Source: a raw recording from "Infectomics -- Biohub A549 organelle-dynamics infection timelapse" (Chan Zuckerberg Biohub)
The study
Live A549 human lung adenocarcinoma cells carrying a fluorescent organelle reporter and a viral-infection sensor are filmed on Mantis, a combined label-free and light-sheet microscope, with or without flavivirus. With this marker, the listed conditions are uninfected (well A2) and Zika virus at MOI 5 (well B2), 9 fields each.

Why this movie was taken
It is one uninfected control field of a systematic collection, not chosen for any event; no virus or vehicle was added. Top panel: fluorescence, green = TOMM20 (mitochondria), magenta = mCherry infection sensor. From general knowledge, not the record, such sensors are anchored in the endoplasmic reticulum and move into the nucleus when cut by viral protease. Bottom panel: label-free phase of the same field, one plane. 55 frames, 30 min apart, 3 to 30 h after the other wells were infected (taking the archive's hours post perturbation as the first frame); 0.186 µm per pixel. The fluorescence projection may not span the cells' whole depth; contrast is fixed, gamma 0.7, and bright parts can saturate. Bleaching, drift and focus are uncorrected. Fields of one well may overlap.

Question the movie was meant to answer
Without virus, how do the cells, their mitochondria and the sensor's distribution look over this period, as a baseline for the Zika well?

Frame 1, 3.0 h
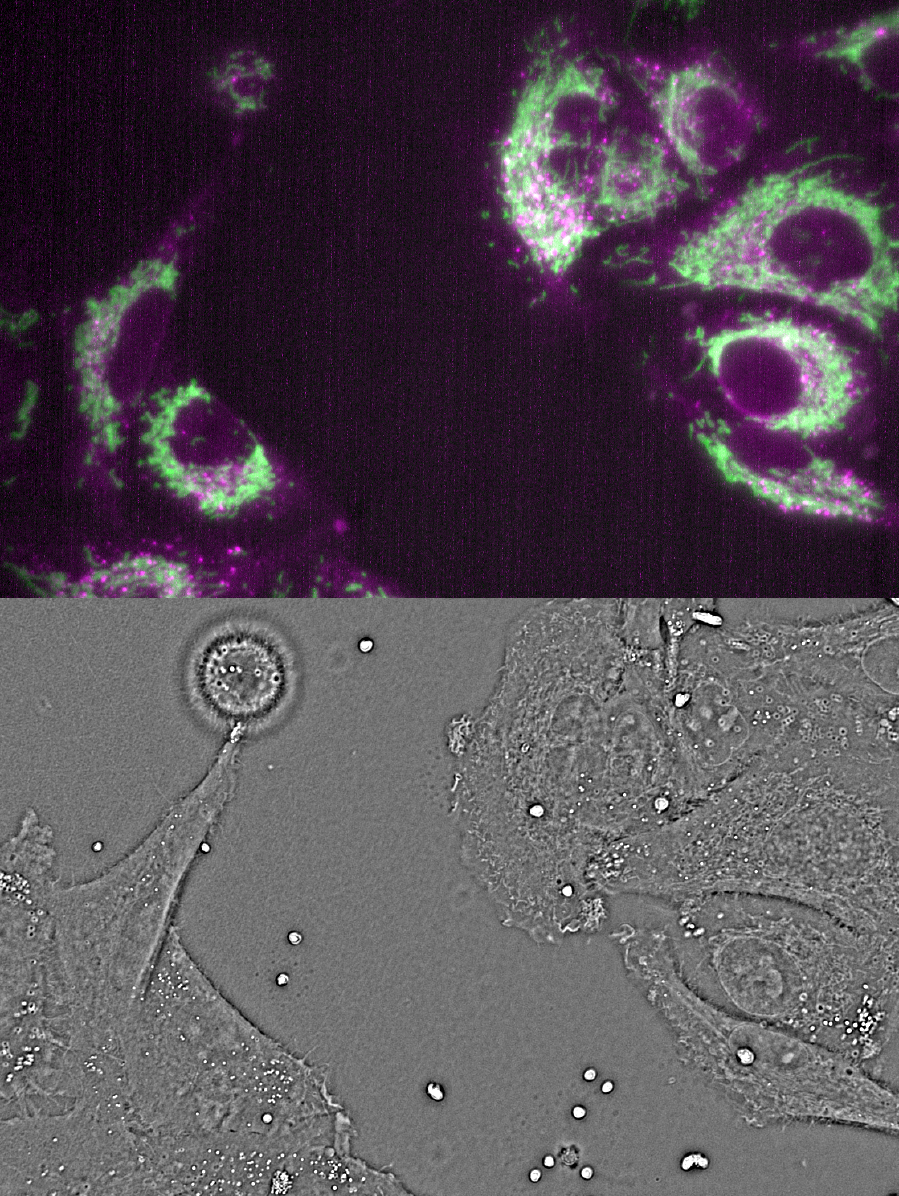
A549 cells are epithelial-like lung cancer cells that spread, crawl and divide on the substrate. Here they form two loose groups with open ground between them, and the leading cell of one group faces the gap with a broad, thin lamella and ruffled edges. TOMM20, part of the mitochondrial outer-membrane import machinery, marks a dense network of short rods and threads packed around each nucleus, with a few filaments reaching toward the periphery. This is the usual arrangement in well-spread cells, where microtubules position mitochondria.

The mCherry sensor should stay anchored in ER membrane unless a flavivirus protease cuts it and frees mCherry to enter the nucleus. With no virus added, the movie tests how stable that distribution is. Already, the sensor appears as a faint cytoplasmic haze plus bright puncta among the mitochondria, probably lysosomes, because mCherry resists acid quenching and can be released from its fusion partner there (PMC3931630), or aggregates. Several nuclei also carry weak, diffuse signal, so nuclear mCherry is not zero at baseline, though out-of-focus light may contribute.

Most spread cells look healthy, with smooth nuclear outlines and visible nucleoli in phase. The large, broad cell behind the leading one differs: its nucleus is evenly mottled, without clear nucleoli or rim, perhaps because chromatin is already condensing for mitosis. One rounded cell, about 14 µm across with sparse mitochondria, sits at the tip of a neighbour's tapering process; it could be mitotic, poorly attached or dying, and later frames should decide.

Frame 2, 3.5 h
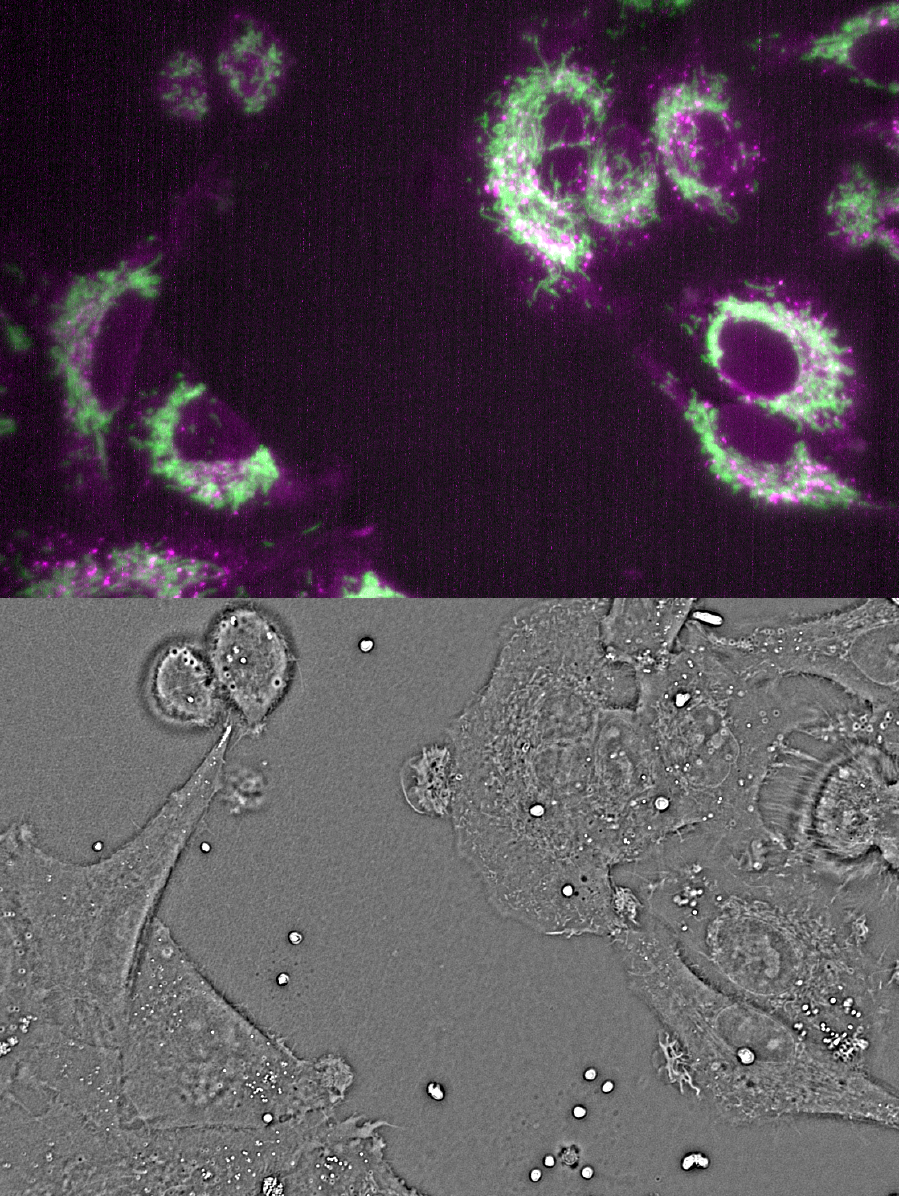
The rounded cell has divided, which settles the earlier question: it was mitotic, not dying. Two smaller, touching cells now sit in its place, and each carries TOMM20-labelled mitochondria, so both daughters inherited part of the network. They are still rounded and have not begun to spread.

In the other group, the large, well-spread cell with the mottled nucleus has rounded up within 30 min and is probably already dividing. It leaves a fan of retraction fibres attached to the substrate, its outline is pinched beside the field's edge, and its broad mitochondrial network has condensed into one compact mass on this side of the pinch and another beyond it. Rounding is expected in mitosis, when adhesions shrink and cortical actomyosin tension rises. The field edge hides most of the second half, so separation itself is not shown.

Interphase neighbours keep their perinuclear mitochondria and sensor puncta, with no obvious gain in nuclear mCherry. For the Zika comparison, rounding alone is therefore not evidence of infection: uninfected cells do it too.

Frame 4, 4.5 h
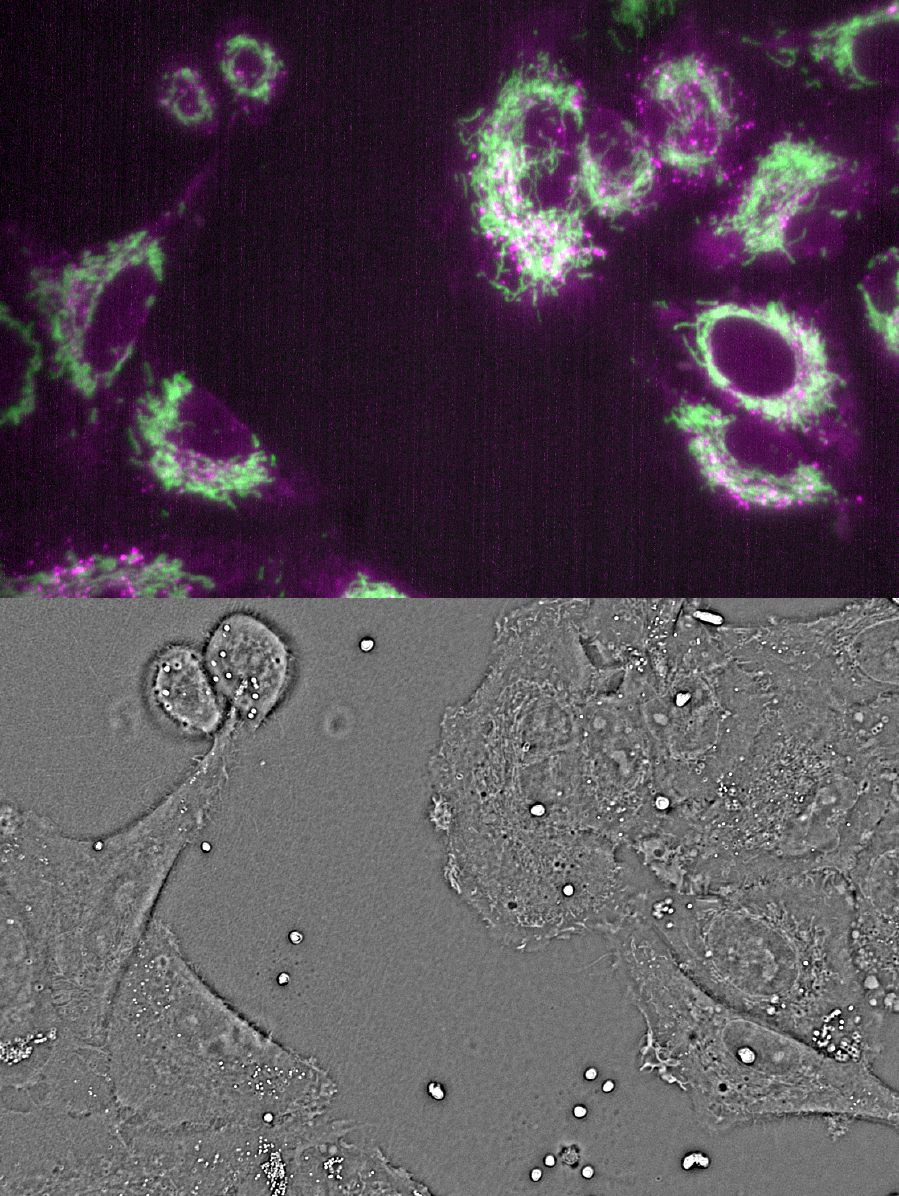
The cell that rounded up at the field's edge has respread within 30 min, probably as two daughters. By 4.0 h a flattened cell lies where it stood, with a second mitochondria-rich cell at the field's edge and a boundary between them, and both persist at 4.5 h. The edge cuts off the second cell. As adhesions re-form and microtubules extend, the visible cell's compact TOMM20 mass has opened into long filaments beside a nucleus with nucleoli.

The earlier daughter pair has not spread after an hour, although TOMM20 now forms clear rings around their centres, consistent with reassembled nuclei. They may lack a firm foothold at their neighbour's tip; exit from mitosis and respreading can evidently be separated in time.

The broad cell facing the gap advances slightly, and sensor puncta gather among mitochondria beside its nucleus, probably through vesicle transport. No nucleus clearly gains mCherry, so the sensor baseline holds through division.

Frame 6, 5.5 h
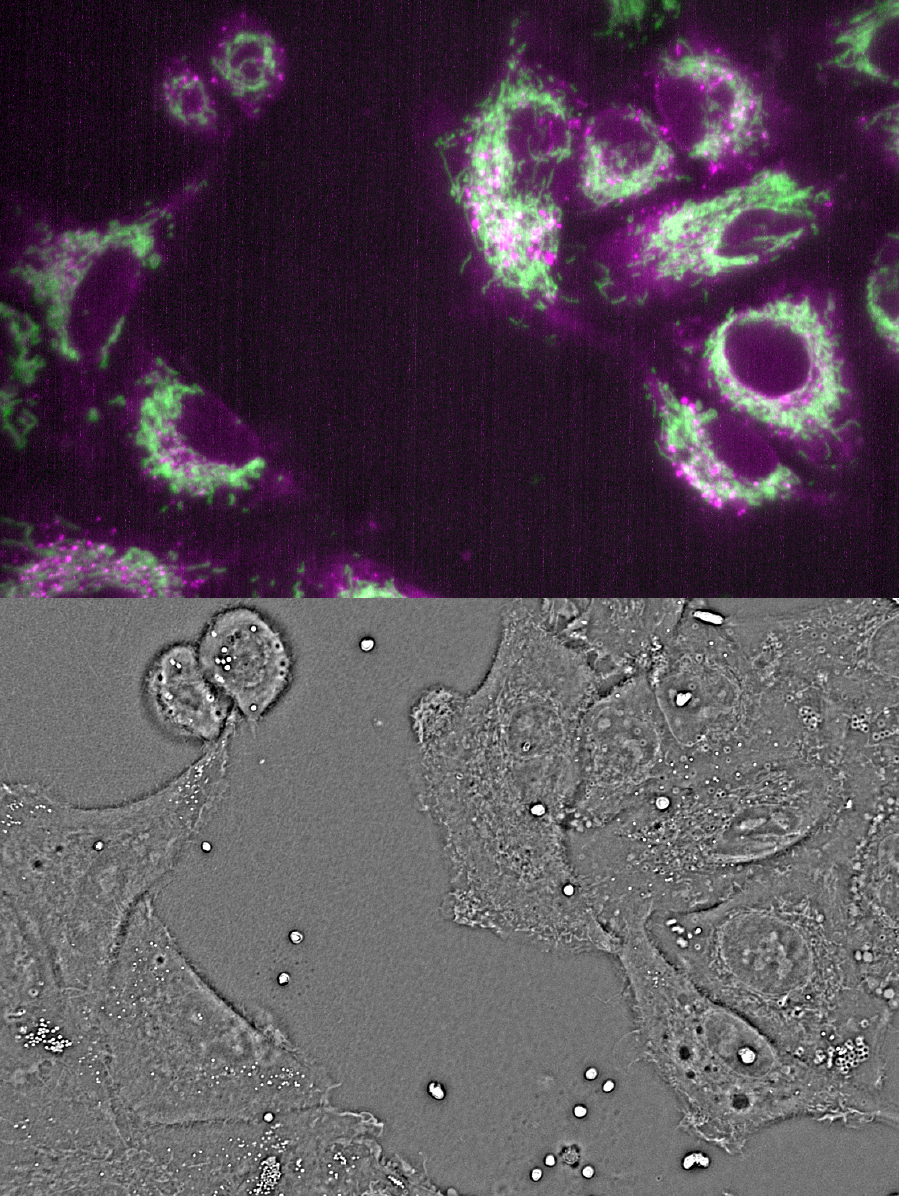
The cells facing the gap are reorganising how they move. The broad leading cell pushes its tip about 6 µm farther into the gap by 5.0 h, then loses that single convex front by 5.5 h: ruffles now concentrate at two separate corners, and the edge between them has drawn in and straightened. Protrusion, usually driven by Rac and branched actin, is probably confined to the corners while actomyosin contracts the rest.

Behind it, a neighbour elongates. Its TOMM20 network, mostly to one side of the nucleus until 5.0 h, now stretches along the cell with strands around and across the nucleus, which looks narrow and creased in phase. Motor transport and whole-cell shape change could both contribute.

The lower cell, which had ruffled at its gap-facing edge, shows large dark vacuoles by 5.0 h, the largest smaller at 5.5 h. These are probably macropinosomes, since A549 carries mutant KRAS and shows high macropinocytosis (PMC8771556). Vacuoles alone therefore need not signal infection.

The daughter pair remains rounded two hours after division was seen, but keeps its mitochondrial rings. Sensor puncta stay perinuclear, without clear nuclear gain.

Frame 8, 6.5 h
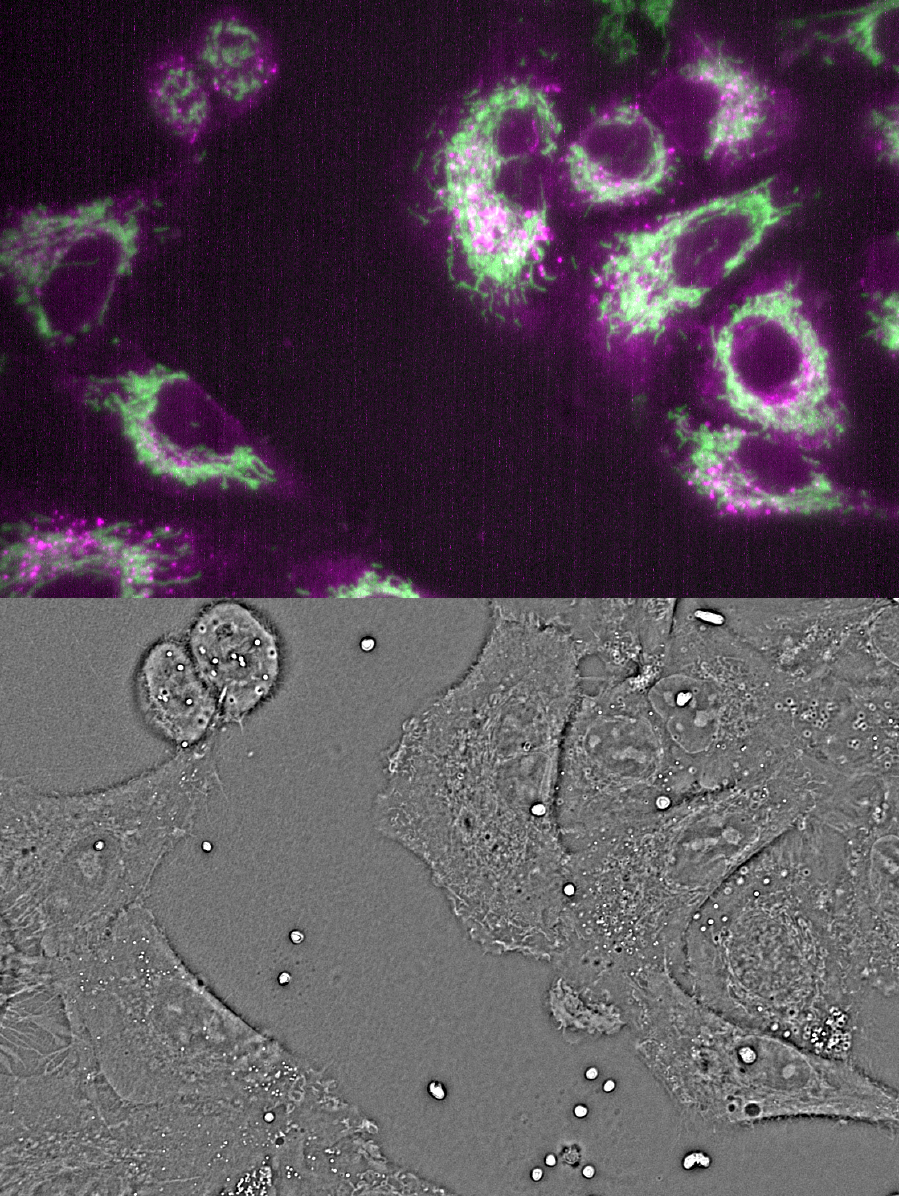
The cells bordering the gap are changing which of them leads. The broad front cell has joined its two ruffling corners into one convex, ruffled edge, several micrometres farther out than the drawn-in stretch, so the split was transient. Behind it, the elongated neighbour's mitochondria have shifted gapward. A separate ruffled lamella now emerges between the front cell and the lower cell, probably this neighbour's, since faint mCherry haze extends that way. Its nucleus has opened from a narrow, creased shape to a broader oval, suggesting compression has eased.

The lower cell meanwhile withdraws its gap-facing side and extends away from the gap, with mitochondria spreading along the new axis. Its vacuoles have shrunk, which fits macropinosome maturation.

The daughters are still rounded three hours on, and their mitochondrial rings look more broken, perhaps through rearrangement or focus. In the cell with the large mitochondrial ring, sensor signal concentrates against the nuclear edge. This looks like a perinuclear cluster rather than the even nuclear filling expected from cleavage.

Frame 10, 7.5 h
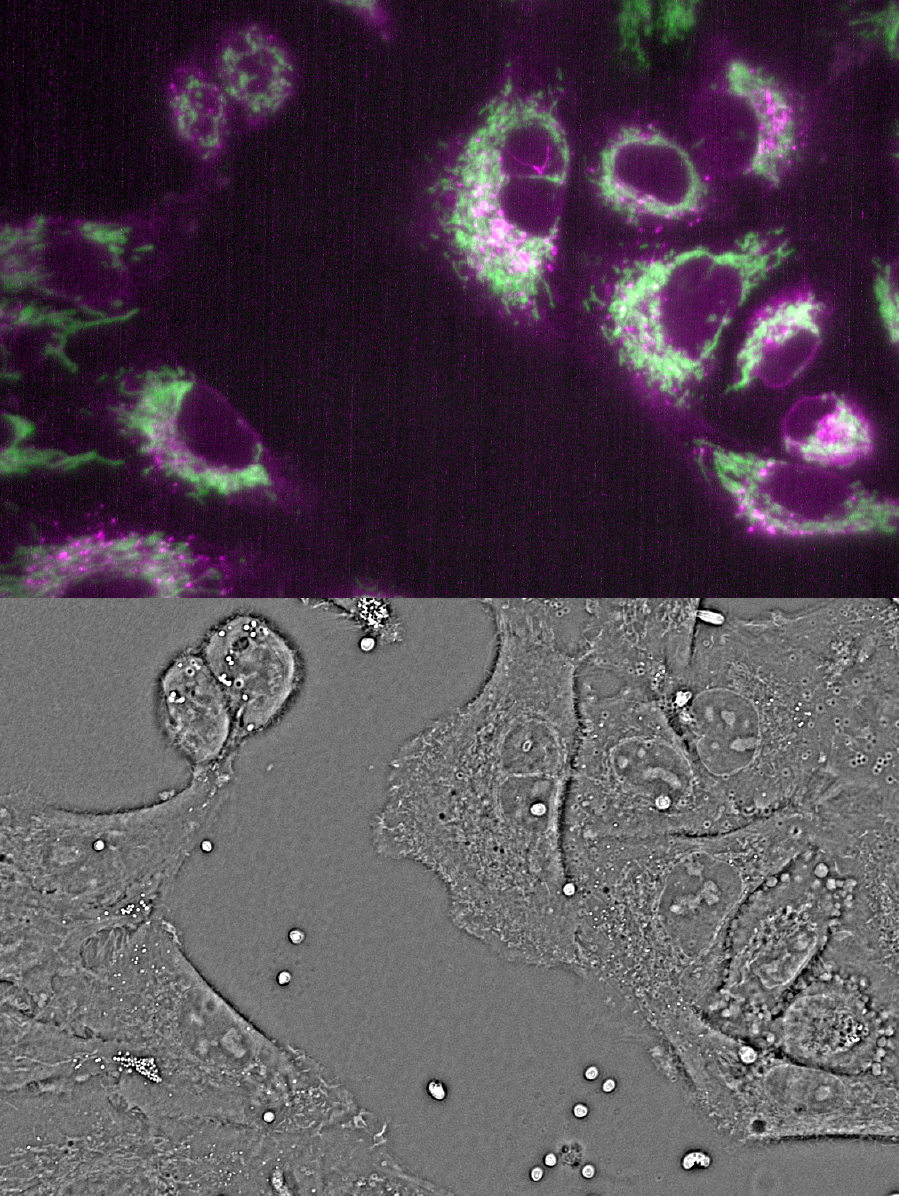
The cell with the large mitochondrial ring completes a division within an hour. By 7.0 h it has rounded up on retraction fibres, with mitochondria and sensor puncta kept outside a dark centre, probably the spindle region that membranes are excluded from. By 7.5 h two smaller cells occupy its place, both already flattening, in contrast with the earlier pair, still rounded four hours on. The sensor cluster seen at its nucleus at 6.5 h may have been organelles gathering before mitosis.

Each daughter inherits mitochondria and sensor, massed on one side of its nucleus. A thin mCherry rim now outlines these nuclei, as expected if ER-anchored sensor joins the re-forming envelope. In the front cell, mCherry lines cross one of two adjoining nuclear profiles, probably envelope folds; the cell is binucleate or deeply lobed. Rims and folds should not be scored as cleavage.

As the dividing cell freed space, its gapward neighbour broadened and its nucleus widened. Its ruffled lamella has merged into a smoother, continuous front.

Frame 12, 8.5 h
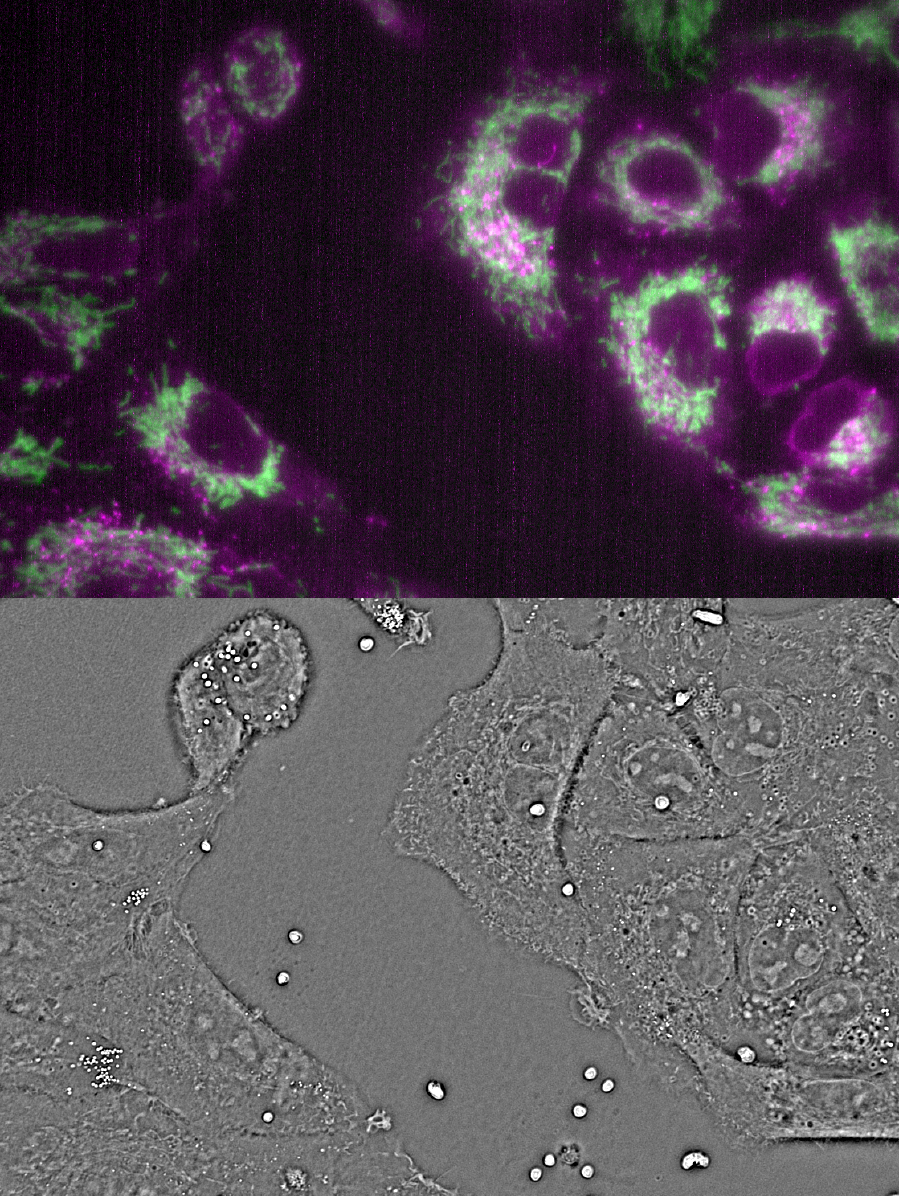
The new daughters are re-establishing interphase organisation and taking back space from their neighbour. They flatten over the hour, their nuclei enlarge and nucleoli become visible in phase, as expected once chromatin decondenses, nuclear import resumes and ribosome production restarts. The nuclei face each other, while TOMM20-labelled mitochondria and sensor puncta mass on the far side of each. This polarity probably reflects centrosomes still near the former spindle poles, gathering organelles along microtubules.

The sensor rim persists around both nuclei, with diffuse signal inside. Because rim and interior appear together after envelope reassembly, overlying ER or envelope membrane is a likely explanation; without virus, this belongs in the baseline.

The gapward neighbour withdraws the mitochondrial arm that reached past its nucleus, and the nucleus narrows again, probably squeezed by the spreading daughters. Its widening was therefore temporary. The front cell's leading tip retreats a few micrometres. In the older pair, still unspread, the smaller daughter elongates toward its attachment, perhaps beginning to gain grip.

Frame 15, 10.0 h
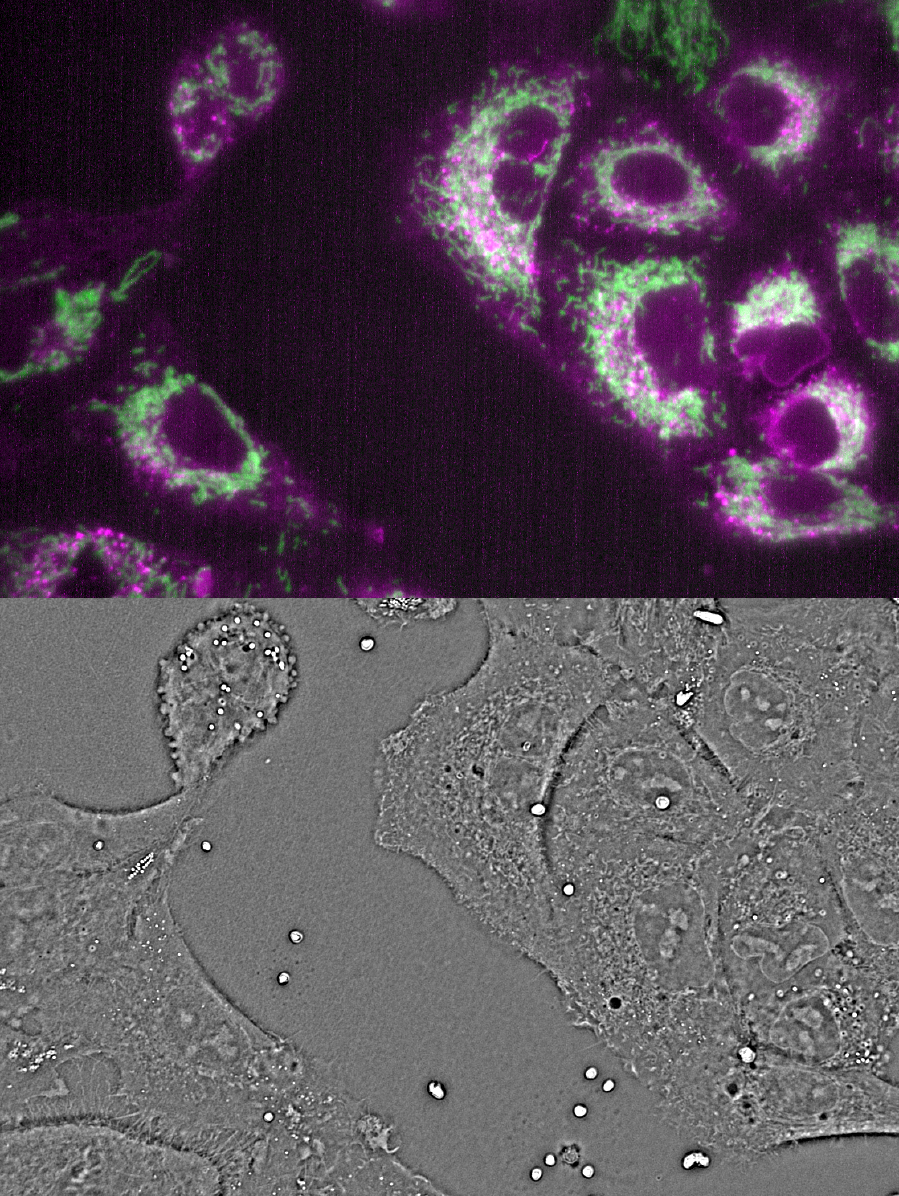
The newest daughters are still remodelling as interphase cells. The upper one's nucleus, smooth at 9.0 h, folds into a cleft, lobed shape by 9.5 h and stays so, with the sensor rim following the folds. Uneven envelope growth or pressure from crowding could cause this. Its sister's mitochondria spread from a one-sided mass into a crescent around a rounder nucleus, so that post-mitotic polarity is relaxing. Neither nucleus shows a cleavage-like gain in mCherry; nuclear lobing belongs in the baseline.

The front cell regains a few micrometres of ground, with TOMM20 filaments extending gapward, so its retreat was temporary.

In the opposite group, the neighbour that tethers the older pair withdraws toward the field edge. Most of its mitochondria have left view by 10.0 h, leaving a thin, sensor-bearing arm to the pair, while a second, mitochondria-rich cell moves up beneath that arm. The lowest cell pulls back between 9.5 and 10.0 h, leaving fine retraction fibres, while its mitochondria draw around a dark centre. This may be mitotic rounding.

The older pair now shares one blebbed outline without a clear cleft. Tight overlap or failed abscission and re-fusion are both possible; two mitochondrial groups remain.

